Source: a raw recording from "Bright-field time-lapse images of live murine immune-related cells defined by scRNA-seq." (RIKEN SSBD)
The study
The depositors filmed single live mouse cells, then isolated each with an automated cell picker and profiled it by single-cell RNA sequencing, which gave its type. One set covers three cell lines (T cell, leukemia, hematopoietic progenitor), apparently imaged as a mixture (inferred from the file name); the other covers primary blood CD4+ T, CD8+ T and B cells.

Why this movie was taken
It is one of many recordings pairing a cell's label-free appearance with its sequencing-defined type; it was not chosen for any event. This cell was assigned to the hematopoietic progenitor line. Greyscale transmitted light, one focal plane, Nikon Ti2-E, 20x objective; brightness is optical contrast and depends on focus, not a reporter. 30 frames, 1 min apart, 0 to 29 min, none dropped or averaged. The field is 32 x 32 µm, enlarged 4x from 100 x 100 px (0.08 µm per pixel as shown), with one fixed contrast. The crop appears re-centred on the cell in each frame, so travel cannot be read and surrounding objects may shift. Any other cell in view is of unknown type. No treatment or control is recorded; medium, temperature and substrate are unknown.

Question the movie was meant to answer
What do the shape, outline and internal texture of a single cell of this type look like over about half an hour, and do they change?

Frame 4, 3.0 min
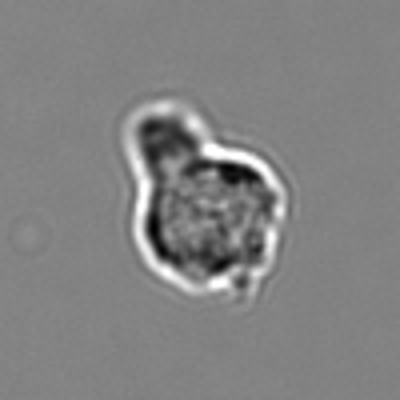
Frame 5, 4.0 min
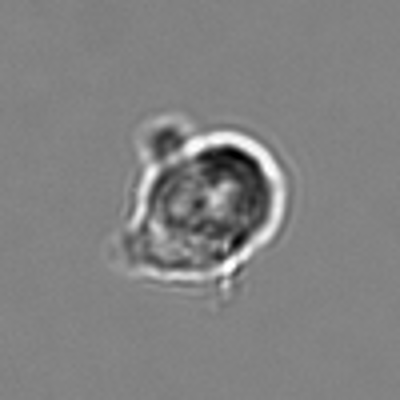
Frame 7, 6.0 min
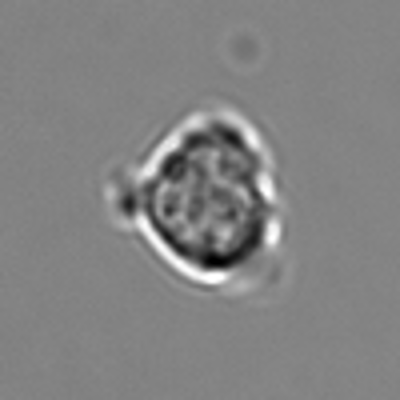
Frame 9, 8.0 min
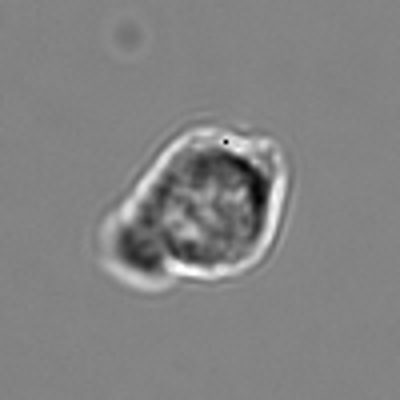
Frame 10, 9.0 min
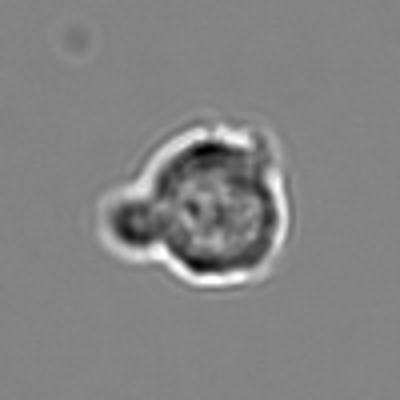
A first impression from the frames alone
Knob filling recurs about every 5 min, then faster as travel slows. Seen: the knob is large near 3, 8, 13, 18-19 and 23 min, then at 26 and 29 min. The body is rounded or compact near 5, 10, 15, 21, 25 and 28 min. The intervals are therefore about 5 min at first and about 3 min at the end, when the cell also travels least. Inference: this could be a loosely rhythmic contraction that squeezes cytoplasm into the rear and then recovers it, with a rhythm that changes with grip or speed. The summary called the intervals irregular, but in order they look like a regular rhythm that shortens. Established: pulsed RhoA and myosin activity is known in other cells. Caution: there are few cycles, 1 min sampling is coarse, the peaks were picked by eye, and tilt changes the apparent knob size.

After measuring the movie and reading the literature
One cell's knob swells about every five minutes
In one of six filmed cells, a knob thought to be the cell's rear swelled and shrank about every five minutes for some twenty minutes, but the rhythm then broke down, appeared in none of the other five cells, and may partly reflect the knob tilting out of focus.

The rhythm appears in one of six cells and is not significant over that cell's whole record (p=0.095-0.40). Tests that would establish its cause, a z-stack, faster sampling and a myosin or RhoA reporter, cannot be run on these data.

The cell is a mouse hematopoietic progenitor with a dark knob on one side, probably the uropod that blood progenitors can form (PMC2794375), though no marker proves it. The first reader thought the knob filled every 5 min, then every 3 min as travel slowed, with the body rounding between fillings.

The fillings are there. Apparent knob area peaks at 3, 8, 13, 19, 23, 26 and 29 min, about 1.8-7 times the neighbouring minima, and thresholds, knob length and dark-core area agree on the frames. The early spacing is suggestive. The same search applied to shuffled and autocorrelated controls picks 0-21 min and 5.25 min, with p=0.002-0.006 for area, 0.011 for automatic tracking and 0.02-0.04 for length. Correcting for six cells weakens all of these. A rhythm fitted to the first 15 frames predicts later ones modestly (p=0.03-0.04), but longer training does not (p=0.07-0.17).

The remaining parts fail. Speeding up rests on two 3-min intervals, one ending on the last frame (trend p=0.056), and shuffled data average 4 min between peaks. The body is not measurably rounder at the named times (p=0.09-0.37). Travel is unreadable in the re-centred crop; debris only hints at slowing.

None of the five other movies shows the rhythm (p=0.42-0.96), although one of this size would usually be detected if tracking were correct. Tracking is imperfect in two of the knobbed cells.

Projection could produce part of it. Large knobs are also sharper knobs (rho=0.77), independently of body sharpness, and removing sharpness removes the rhythm (p=0.17), although that correction may also remove real size change. The rest of the cell does not shrink as the knob fills (rho=-0.14), but the expected loss is tiny. A cycle near 50 or 74 s could alias to 5 min. Cropping and contrast do not explain it.

Minutes-scale rear cycles are already known: 100 s in T cells (PMC9090490), rear RhoA bursts once or twice per 10 min in a cancer line (PMC7380942), and rear cycles near 8 min in matrix (PMC9395190). What is left as new is one progenitor with a possible 5-min knob rhythm lasting about 20 min. Contraction, cytoplasmic filling and any dependence on speed are untested.

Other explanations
1) Projection: knob tilting or moving in height relative to the single focal plane. About 30%, and can coexist with the main explanation. Knob area tracks knob edge sharpness (rho=0.77) and halo (0.83), not body sharpness (0.09); small knobs often look blurred; total outline grows with the knob (rho=0.60). After regressing out sharpness, first-20-frame periodicity is lost (p=0.17). Against: larger knobs naturally give stronger edges, so that regression may remove real signal; sharpness alone has no 5-min peak (5.5 min with only 19% of variance over the record; 8.2 min in the first 20 frames).
2) Chance regularity in random shape change, about 20%. For: 1 of 6 cells, whole-record p=0.095-0.40, 3-4 intervals, late irregularity, training on 18-20 frames p=0.07-0.17. Against: segment-scan p=0.002-0.011 for area measures, prediction from 15 frames p=0.03-0.04.
3) Aliasing, about 5% (inference): apparent 5.2 min at 1-min sampling could be a cycle near 74 or 50 s. A strict 100 s cycle would alias to about 2.5 min.
4) Cropping, contrast or segmentation artefact, <2%: re-centring moves the cell but does not change its shape; contrast is fixed, no frames were averaged or dropped (record); thresholds agree.
5) Rhythm changing with grip or speed: not supported (trend p=0.056; speed unreadable).

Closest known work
Nearest: PMC9090490 (opened), mouse CD8 T cells in 3D matrix, periodic shape oscillation about every 100 s with uropod contraction. Same: cyclic rear change in a migrating blood cell. Differs: about 3x faster, 3D imaging, matrix, differentiated T cells.
PMC7380942 (opened): MDA-MB-231, rear RhoA bursts 1-2 per 10 min. Same: compatible rear interval. Differs: cancer cells, reporter, no knob.
PMC9395190 (opened): matrix contraction-extension cycles, rear 7.5 min (non-migrating) and 7.8 min (migrating). Same: minutes-scale cycles. Differs: matrix force, other cell type.
PMC11378911 (opened): pulsatile excitable Rho in endothelial retractions; mechanism lead only.
PMC2794375 (opened): human CD34+ cells form uropods; no rhythm in the passages read.
PMC2705188 (opened): non-adherent DT40 cells contract vigorously after microtubule disruption; no period in the passages read.
Left as new: at most a ~5-min knob rhythm in one mouse progenitor line cell; searches for this in progenitors found nothing.

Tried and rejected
Opening residual for the knob: missed or nearly missed broad knobs at 3, 8, 9, 19 and 23 min and truncated others; replaced by the body-circle sector. Body-knob area exchange: no correlation, underpowered. Debris as speed marker: few frames, not provably fixed. Whole-length periodicity: not significant. Regressing out sharpness: rhythm lost (p=0.17), ambiguous. Prefix-only scan (p<1/1500): set aside for the wider segment scan, because the prefix form was chosen after seeing the early regularity; the segment scan is itself only partly free of that.
Cannot be run here: z-stack, faster sampling, myosin or RhoA reporter, true cell track.

